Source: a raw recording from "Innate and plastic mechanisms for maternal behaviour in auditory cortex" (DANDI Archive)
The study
The authors image calcium in excitatory or inhibitory neurons of the auditory cortex of female mice while playing pure tones, recorded pup distress calls, or altered calls. They ask how much of the cortex's sensitivity to pup calls is innate, and how experience with pups and oxytocin shape it.

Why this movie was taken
It belongs to the set from pup-experienced virgin females (co-housed with a mother and litter). Left auditory cortex in vivo, two-photon imaging; strain listed as C57BL/6. The single grey panel shows a calcium indicator (type not recorded) in inhibitory neurons; a cell brightens as calcium rises with firing. Prototypical pup calls (with the most common interval between syllables) were played, but sound times are not stored, so brightening cannot be tied to a particular call. Imaging rate about 3.9 frames per second; the clip is 228 frames, 0 to 58.11 s, from raw frames 520-753 of 1220. Each frame is a centred running mean of 7 frames (1.8 s), which blurs fast changes, with 1.3 px smoothing, fixed contrast and 1.5-fold enlargement. Flickering grain is photon noise. Motion and bleaching are not corrected; scale is not recorded; the picture may be rotated or mirrored. It was not chosen for its content and may be uneventful.

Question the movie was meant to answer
Do inhibitory neurons in the auditory cortex of an experienced virgin change their calcium signal while prototypical pup calls are played, and if so, which cells and how?

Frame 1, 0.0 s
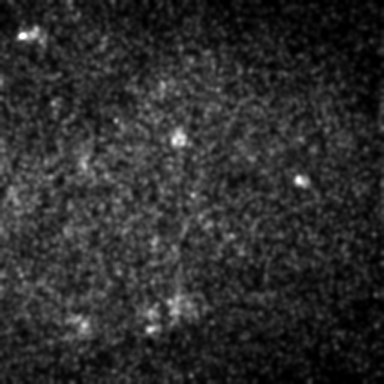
Interneurons in this patch of auditory cortex release GABA onto pyramidal cells and onto one another, shaping when and how strongly the circuit answers sound. When an interneuron fires, voltage-gated channels let calcium in and the indicator brightens; pumps and buffers then clear the calcium over hundreds of milliseconds or longer. Inhibitory cells are a minority in cortex, roughly a fifth of neurons, so the dark space between them is probably full of unlabelled excitatory cells and their fibres. In earlier work on maternal auditory cortex, pup experience and oxytocin adjusted inhibition to match excitation evoked by calls. The experiment asks whether call playback recruits these cells in an experienced virgin.

At the start the population looks mostly quiet or dim. A handful of compact spots, probably cell bodies or parts of them, stand above a weak, grainy neuropil: one near the middle, one well apart from it, a patchy group near a corner, and a loose cluster at the opposite edge. A faint thin process, probably a dendrite, seems to run from that cluster toward the central cell. One frame cannot separate active firing from high resting calcium, strong indicator expression or autofluorescence, so these spots serve as the baseline.

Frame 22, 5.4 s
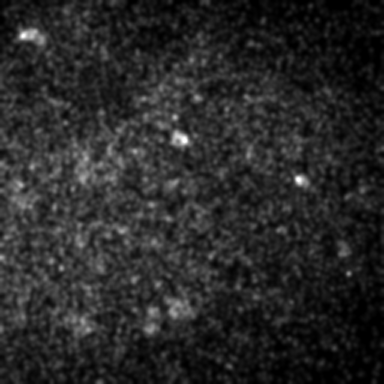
One interneuron in the loose cluster fires a brief burst, probably several spikes, and then clears its calcium. Its body is much brighter by 1.0 s, fades through 1.8 and 2.6 s, and is back to a dim patch by 4.6 to 5.4 s. The rise takes under a second and the fall about three, as expected when channels admit calcium quickly and pumps and buffers remove it slowly; the averaging blurs the true onset.

Bead-like points along the process above the cell brighten with it and then vanish, which supports the process belonging to this neuron. Spikes spreading back into a dendrite would do this, as would calcium entering along an axon. The trace seen at 0.0 s may already have been the start of this event.

The central, isolated and corner cells stay nearly steady, which argues against a focus shift and suggests sparse rather than population-wide recruitment. A call could have driven this cell, but spontaneous firing would look the same.

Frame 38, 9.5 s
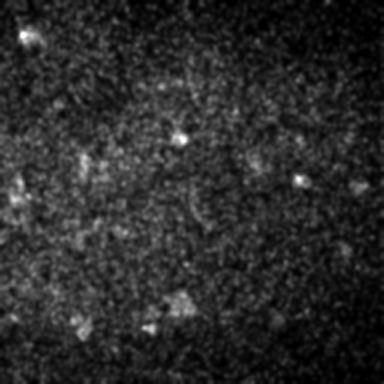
Several dim interneurons gain signal together between about 2 and 9.5 s, either because they share a slow calcium rise or because a slight change in depth brings them all closer to focus. The rounded partner beside the cell that fired first climbs by about 8.4 s to several times its low point at 2 s. The cell beyond the isolated one, the cell below it and the cell at the edge near the elongated patches also brighten, each by more than photon noise allows. The cell that fired stays at rest, so this is not a repeat of its burst.

Shared drive, from a call or a change in arousal, could raise calcium in many interneurons at once, and the slow, graded pace would suit it. The isolated and corner cells dip at about 7 to 8 s and then recover, while the central cell is briefly brighter, but each of these swings is only marginally larger than noise. A signal common to dim cells and absent from bright ones would also fit a depth change, because cells near the edge of focus are the most sensitive to it. The two causes cannot be separated here, and neither is tied to a call.

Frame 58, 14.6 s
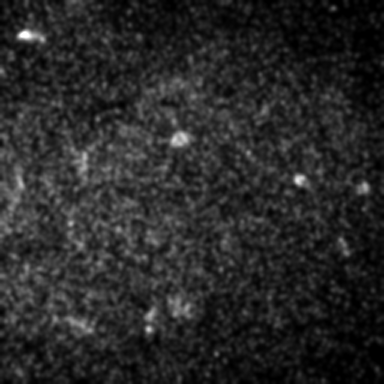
No interneuron fires a clear burst here, and the cell that fired first stays at rest throughout. The slow changes in the dim cells now part company. The cell beyond the isolated one keeps gaining until about 14.3 s, while the cluster cell's partner loses about half its signal between 11.5 and 14.6 s and the edge cell also fades. The central cell eases down from about 11.5 s. Calcium clearing from one cell as another gains would do this, as would a slight depth change acting differently on cells at different levels; the movie does not distinguish them.

The central cell passes from a compact spot to a rim around a dimmer centre by 14.6 s. Many cytosolic calcium indicators are largely excluded from the nucleus, so a dim centre is expected in a cell cut through its middle. At this low signal, however, photon noise alone can give a fixed cell a rim, a gap or a point from one second to the next, and this change stays within that range. It therefore does not show that the tissue moved. The same holds for the strand-like and rounded outlines in the loose cluster.

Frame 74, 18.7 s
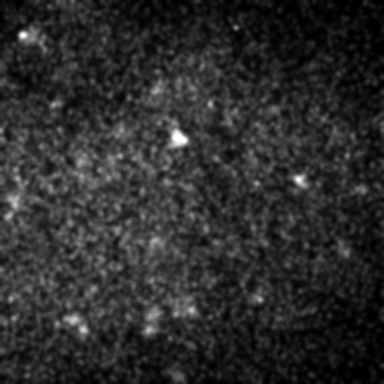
The central interneuron brightens by about half between 15.6 and 17 s and then stays bright, which would fit a modest, sustained calcium rise, although a small change in depth could do the same. Its rim fills and its outline becomes pointed as it brightens, but bright parts also reach the top of the display range, so the filling follows partly from the brightness itself and does not require a new section through the cell.

The other cells give no common pattern. The edge cell recovers from a low near 15.4 s to well above its usual level by 18.7 s. The cell beyond the isolated one loses about half its signal by 16 s, the cell below it almost disappears by 17.4 s, and the main body of the corner cell dims over the same seconds. The isolated cell's dip as the central cell rises is within noise.

The cell that fired first reaches its lowest level so far at about 18 s, so it takes no part in the central cell's gain. Mixed gains and losses suit independent slow activity as well as slight depth changes, and a call response remains unproven.

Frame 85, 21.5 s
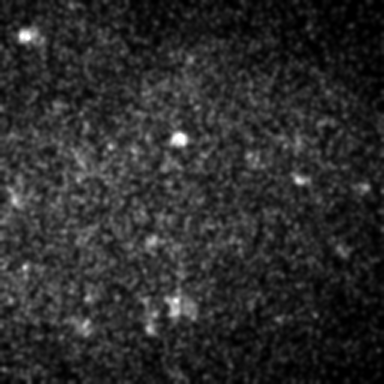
The interneuron in the loose cluster nearest the faint vertical process probably fires again. Its signal climbs from its low of about 19 s to nearly double its resting level by 21.5 s, crossing the halfway point near 20.5 s. The process rising from it toward the central cell brightens at the same time and is at its clearest since the first burst. Calcium entering soma and neurite together would do this. The rise takes about two seconds and reaches roughly half the height of the first burst, as expected if spikes arrive spread out rather than in one tight group.

Its rounded partner peaks earlier, at about 19.7 s, and is already falling while the firing cell rises, so the two are probably separate structures or cells. A pure focus shift could exchange them, but it would have to brighten the process as well.

The corner cell nearly doubles from about 20 s to a peak near 21.7 s, in step with the cluster cell. The spot between the central cell and the cluster, perhaps a neurite crossing the plane, also strengthens, while the central cell stays bright without further change. A drive shared by the cluster and corner cells is possible, though one coincidence is weak evidence and no call time is known.

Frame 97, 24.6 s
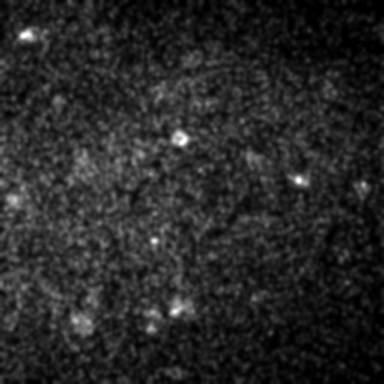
The cluster interneuron keeps its calcium raised through this interval, so its firing probably continues or repeats. Its signal dips slightly at about 22.3 s, rises to a second peak of roughly twice resting level near 23.8 s, and is still high at 24.6 s, while the process above it remains faintly traceable. A single burst should have been largely cleared after three seconds, as the first one was, so fresh spikes are probably replacing the calcium that pumps remove.

The spot between the central cell and the cluster is at its brightest at about 23.6 s, near the same second peak, and may be a swelling on a neurite. It does not follow the cluster cell elsewhere, so it need not belong to it. The larger cell beside the cluster brightens briefly near 23.4 s.

The corner cell settles back from its earlier peak. The central cell keeps much the same brightness while its outline turns into a nearly closed rim by 24.6 s. The dim centre may be its nucleus, but a rim of this kind is within what photon noise produces in a fixed cell, so it is not evidence of movement. Whether calls recruit the cluster cell remains unknown.

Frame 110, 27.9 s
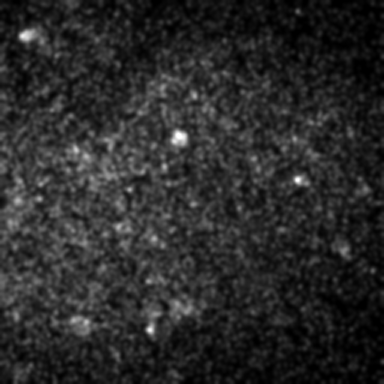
The cluster interneuron clears its calcium and returns to rest. Its signal passes halfway down at about 25.1 s and reaches its resting level by 26.1 s, where it stays to 27.9 s. The faint process above it lasts a little longer and is gone by about 27.6 s, although at this signal level the delay is uncertain. Pumps and buffers removing calcium once firing stops explain the fall, which is at least as quick as after the first burst.

The cell's outline becomes diffuse as it dims, as expected when a weak signal sinks toward the grain; no change of section is needed. Its rounded partner recovers to its usual level from about 26.6 s, so the two again vary separately.

The central interneuron is brightest near 26 s and somewhat dimmer by 27.9 s, a change no larger than noise, as are its alternating pointed and rounded outlines. The corner and isolated cells stay near their usual levels, while the edge cell dips near 26 s and returns. No other cell shows a burst, so activity is again sparse, and the silence of the cluster cell gives a baseline against which its next rise can be judged.

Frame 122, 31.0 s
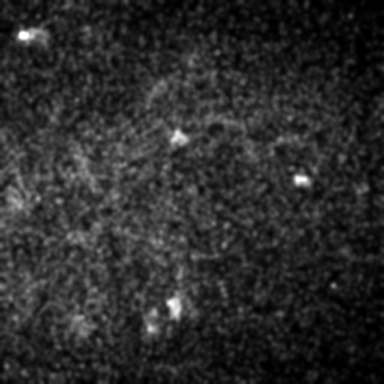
The interneuron in the loose cluster nearest the process fires a new burst. Its body rests until about 30.0 s, passes halfway up at 30.5 s and is about two and a half times resting level by 31.0 s, while the process above it brightens from nothing. Fast calcium entry into soma and neurite together explains both, and the onset is nearly as quick as in the first burst, once averaging over 1.8 s is allowed for. The body looks narrower because the bright soma now stands out from its dim, rounded partner.

Two other interneurons brighten in the same second or so. The corner cell gains about half its signal from 29.4 s, repeating its rise during the cluster cell's previous event. The isolated cell reaches its highest level so far at 31.0 s, although its gain is only marginally larger than noise. The central cell does the opposite, losing about a third of its signal after 29.2 s. A shared input reaching some interneurons but not others would produce this, and could be a call, arousal or local network activity.

Faint curved lines in the neuropil are no stronger than chance alignments of grain, so they do not show neurites entering focus.

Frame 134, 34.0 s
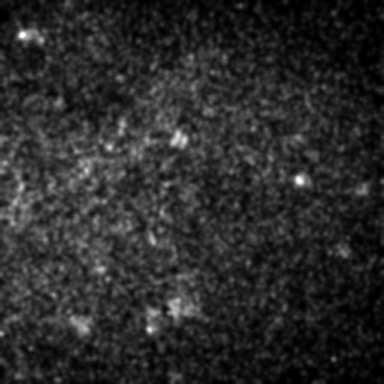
The cluster interneuron completes a full burst and clears it. Its body peaks at about 32.0 s at 2.8 times resting level, nearly the height of the first burst, falls through halfway at 33.3 s and continues down to 34.0 s. The process above it peaks at about 31.7 s and fades by about 33 s, ahead of the soma. A thin process has much membrane for little volume, so it can fill and clear calcium faster than a cell body. The size, the pace and the joint signal in soma and neurite match the first burst, which makes a second strong burst the best explanation.

As the soma dims it looks mottled and its rounded partner reappears beside it, as the weaker signals regain their share of the patch. No new section through the cell is needed.

The corner cell reaches its highest level of the clip so far at 31.7 s, within a fraction of a second of the cluster cell, and falls back with it by 34.0 s. This second coincidence strengthens the case for a shared drive, without showing that calls supply it. The central interneuron stays dim throughout, and its split into two parts is within photon noise, so it shows neither firing nor movement.

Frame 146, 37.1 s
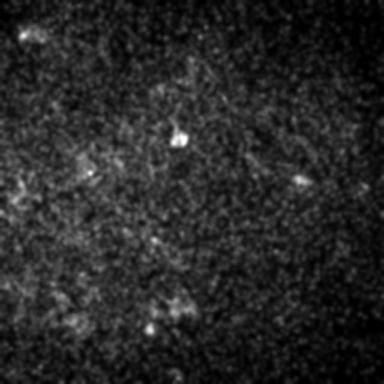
The central interneuron recovers from its dim spell and brightens by about half between 34.6 and 36.9 s, which fits a modest calcium rise, though a slight depth change could add to it. A thin line leading out of the body becomes faintly visible from about 36.4 s and clearer by 37.1 s. It is only a little stronger than the grain, but its place at the corner of the soma suits a proximal dendrite. Calcium entering soma and dendrite together would reveal both.

The cluster cell that fired the burst is back near rest with no new event, and its process stays faint. Its rounded partner instead strengthens by 36.6 s, again varying on its own. The corner cell keeps falling and the isolated cell stays fairly bright until about 36 s before easing. The cell beyond the isolated one fades after 35.3 s, losing about half its signal. These changes run in different directions, so no shared response emerges.

A sharp point in the neuropil appears abruptly at 35.6 s and ends the same way. Its square time course lasts exactly as long as the averaging window, so it comes from one raw frame and says nothing about a bouton or a spike.

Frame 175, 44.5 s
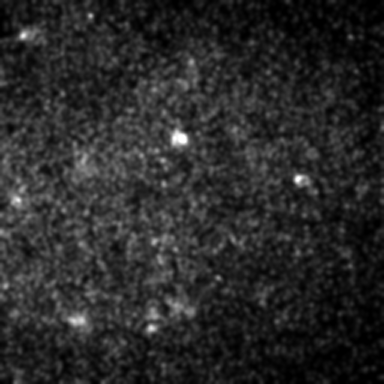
The central interneuron loses about 40 percent of its signal between 37.5 and 39.2 s and then nearly doubles by 42.2 s, staying high to 44.5 s. This is one of the largest changes it has shown and exceeds photon noise. The rise takes about three seconds, so it suits sustained, moderate firing rather than a tight burst. A slow depth change could also do it, but nothing in the cell's outline goes beyond noise, so movement is not shown either.

The bright bead near its faint process from 37.6 to 39.2 s steps on and off abruptly and lasts exactly one averaging window. It therefore comes from a single raw frame, probably photon noise, and is not a swelling or a crossing neurite. The line joining it to the soma may still be a dendrite, and it is lost by about 40 s.

The cluster cell that fired earlier stays at rest for the whole interval, so the central cell's rise is independent of it. The larger cell beside the cluster brightens between about 42 and 44 s, partly in step with the central cell. The isolated cell dips near 41 s and recovers, by little more than noise. Two cells rising slowly together hint at common drive without showing it.

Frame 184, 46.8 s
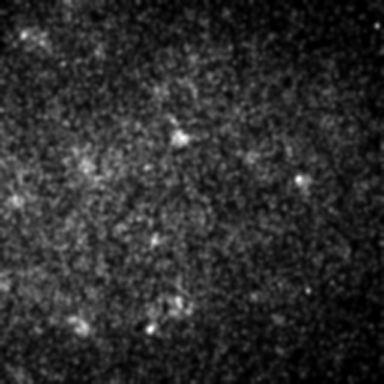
The corner interneuron drops to its lowest level of the clip so far, less than half its usual signal at about 45.3 to 46.1 s, and is starting to recover by 46.8 s. A fall in firing after an active spell would lower its calcium, and stronger inhibition from other interneurons is one possible cause. A local change of depth could also dim it. It is the clearest change in this interval.

The central interneuron also declines, losing about a quarter of its signal by 46.8 s, in keeping with calcium clearing after its slow rise. Its thin process becomes faintly visible from about 46.3 s at the place where a line appeared near 37.1 s. The recurrence makes a real proximal dendrite more likely than grain. Calcium filling soma and dendrite together should not dim the soma, so either a slight depth change or dendritic input without somatic spikes could explain the pair; neither is shown.

The cluster cell stays near rest until about 46.5 s and then begins to rise, with a trace of process above it. The small spot above the cluster strengthens from about 46 s, and one elongated patch is briefly brighter. With the corner cell dimming as these brighten, no shared recruitment appears.

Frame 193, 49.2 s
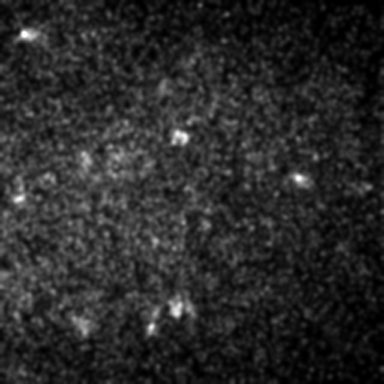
The cluster interneuron fires again. Its signal passes halfway up at about 47.4 s and peaks at 48.4 s at 2.4 times resting level, then eases to about twice resting level by 49.2 s. The process above it brightens from about 46.8 s and peaks near 47.6 s, before the soma, and has faded by 49.2 s. Calcium entering soma and neurite explains this, as in the earlier bursts, though the process is fainter this time.

The whole field shifts sideways by a small amount, greatest near 48 s. The movement is real but only about a twentieth of a cell's width, too little to produce a more than twofold rise by itself. It could reflect a twitch or a change in posture, and such movement often comes with a change in arousal that could also drive interneurons; that link is a guess. A depth component cannot be excluded.

The corner cell climbs back from its low to its usual level over the same seconds. The larger cell beside the cluster brightens near 47 to 48 s and drops by 49.2 s. The central cell stays at its lower level, its process fades, and its notched outline is within photon noise. The cluster cell's rise is therefore not part of a general brightening.

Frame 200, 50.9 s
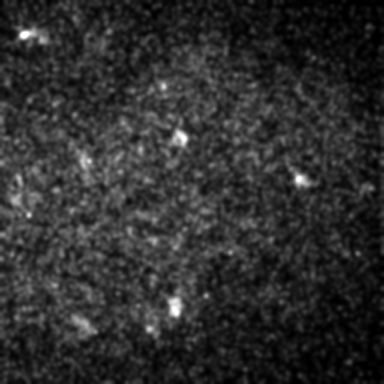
The cluster interneuron starts a new burst before the last one has cleared. Its signal eases until about 49.9 s without reaching rest, then rises within a second to about 2.7 times resting level at 50.9 s. The process above it, barely visible near 50 s, is faintly traceable again by 50.9 s. New calcium adding to what pumps have not yet removed would do this. The body looks compact and filled because it is bright against its rounded partner, which fades almost completely at about 50.7 s.

That loss of the partner as the soma brightens could mean a small change of depth. Yet the partner has varied separately before, and a depth change would not readily brighten soma and process together. Renewed firing is therefore the better explanation, with some refocusing possible.

The isolated and corner cells are steady or gain slightly, by less than noise would need to be surprising. The central cell stays at its lower level, and its partly closed notch does not exceed photon noise. Sharp points near the cluster and edge cells appear abruptly and hold unchanged, as single-frame noise spread by averaging does. A second input arriving within three seconds of the last could come from calls in series or from the network's own activity.

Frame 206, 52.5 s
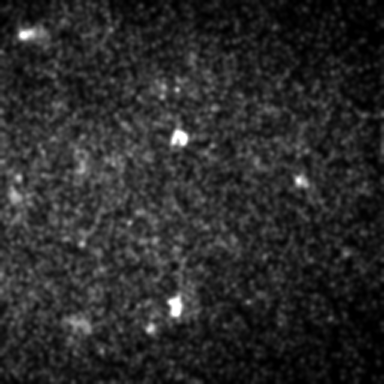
The cluster interneuron reaches the strongest signal of the clip so far. Its body climbs to at least 3.2 times resting level at about 51.5 s and holds there to 52.5 s; its brightest parts exceed the display range, so the true peak is higher. The process above it becomes traceable again and is clearest at about 51.7 s. Calcium entering soma and neurite together, on top of what remained from the burst at 48.4 s, explains the height. A plateau of about a second suggests that firing continued, although the averaging also flattens the peak.

The central interneuron rises as well, from about 51 s, and gains nearly half its signal by 52.5 s. Its outline thickens into a horseshoe whose dimmer centre may be the nucleus, but the change of form is within photon noise while the gain in brightness is not. The corner cell is above its usual level, as in the cluster cell's events near 21.5 and 31.7 s. The isolated cell touches its highest level at about 52.0 s before easing, a change only marginally above noise.

This is the best evidence in the clip for several interneurons being active together. A call, a change in arousal or local excitation could supply the drive, and call timing is unknown.

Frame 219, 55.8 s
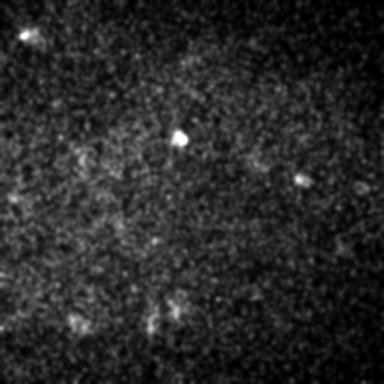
The cluster interneuron clears its calcium after its largest burst, while the central interneuron stays active or at least bright. The cluster cell's body is still strong at 53.0 s, passes halfway down at 54.0 s and is close to rest by 55.3 s. The process above it is gone by 53.8 s, ahead of the soma, as in the bursts at 1.0 and 31.7 s. The fall takes two to three seconds, as expected when pumps and buffers remove calcium, and the mottled look at the end is what a weak signal leaves among the grain.

The central cell does not follow. It goes on rising to its highest level of the clip near 54.0 s, nearly half above its usual signal, and has declined only slightly by 55.8 s. A gain held this long suggests continued moderate firing or slower calcium removal, perhaps because this cell buffers calcium more strongly; a small depth change could also sustain it. Its horseshoe outline fills as it brightens, partly because it reaches the top of the display range.

The corner cell eases back toward its usual level, and the isolated cell varies within noise. If one input started the cluster and central cells together near 51 to 52 s, they handled it differently afterwards.

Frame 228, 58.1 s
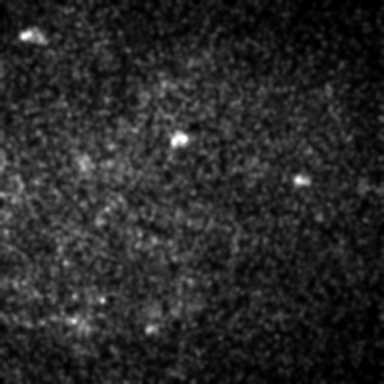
The interneuron in the loose cluster nearest the process falls below its usual resting level and is hardly distinct by 57.6 to 58.1 s. Calcium clearance explains the return to rest by about 56.8 s. The further drop resembles its low near 18 s and is only a little larger than noise; slight defocus or stronger inhibition could add to it. The rounded partner has also stayed weaker since about 50.7 s, which gives a small depth change some support.

The central interneuron declines from its long high to near its earlier level, as calcium finally clears. The notch in its outline, the shrinking of the larger cell and the strand beside the cluster do not exceed what photon noise does to dim cells. The beaded segment below the elongated patches and the sharp point above the larger cell are equally likely to be grain.

The clip therefore shows one interneuron that fires repeatedly: strong bursts peaking at about 1.3, 32.0 and 51.5 s, one of intermediate size at 48.4 s and a longer, weaker event at 20.5 to 25 s. The corner and central cells also change beyond noise, partly in step with it. Calls cannot be credited with any of these, because their times are missing.

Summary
Auditory cortical interneurons release GABA to shape when and how strongly the circuit answers sound. Spikes admit calcium quickly and pumps and buffers clear it slowly, so the indicator rises fast and decays over seconds. Activity here was sparse but recurrent. One interneuron in the loose cluster fired strong bursts peaking at about 1.3, 32.0 and 51.5 s, at 2.8 to 3.2 times its resting level, with the last the largest. It also had an intermediate event at 48.4 s and a longer, weaker one from 20.5 to 25 s. A thin process above it brightened each time, most clearly in the first and third events, and in the strong bursts it faded before the soma.

The corner and central interneurons also changed by more than photon noise. The corner cell rose near 21.7, 31.7 and 52 s with the cluster cell, and fell to less than half its usual signal near 45.5 s. The central cell rose slowly from 39.2 to 42.2 s, and from 51 s to a plateau at about 54 s.

The rims, points and gaps in the central cell's outline are within what photon noise does to a fixed cell this dim, so they do not show movement through focus. Sideways movement was tiny, about a twentieth of a cell's width near 48 s. Small depth changes cannot be excluded, especially for the dim cells that gained together between 2 and 9 s.

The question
Partly. Inhibitory neurons did change their calcium signal during the session: clearly the cluster cell, in five events; more modestly the corner and central cells; perhaps the isolated cell. Most other cells showed little beyond noise or small slow changes. The cluster and corner cells, and less surely the isolated cell, tended to rise together, so some shared drive is likely, but there was no burst across the whole population. Whether pup calls drove any of it is not answered, because sound times are missing and spontaneous or arousal-linked firing would look the same. One clip, without a naive animal, also cannot show an effect of experience.

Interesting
1. One interneuron gave all the large bursts. Responses to natural sounds in auditory cortex can be sparse and differ between neighbouring cells (PMC5830453), so it may be tuned to these calls, or simply be more excitable or better in focus. Stimulus-aligned repeats, the remaining frames and subtype labelling would test this.

2. The process brightened with the soma in every event and cleared first in the strong bursts. Back-propagating spikes in a dendrite, or calcium entry along an axon, could do this, and a thin process should clear faster than a cell body. I am confident of the shared timing, less so of which kind of process it is. Faster imaging with a cell fill would test it.

3. The corner cell followed the cluster cell in three of its five events but not at 1.3 s. Common input is the simplest explanation, with chance less likely but not excluded. The small sideways shift near 48 s raises the possibility that movement or arousal contributes. Recording behaviour and sound times together, with a calcium-independent label to track depth, would separate these.

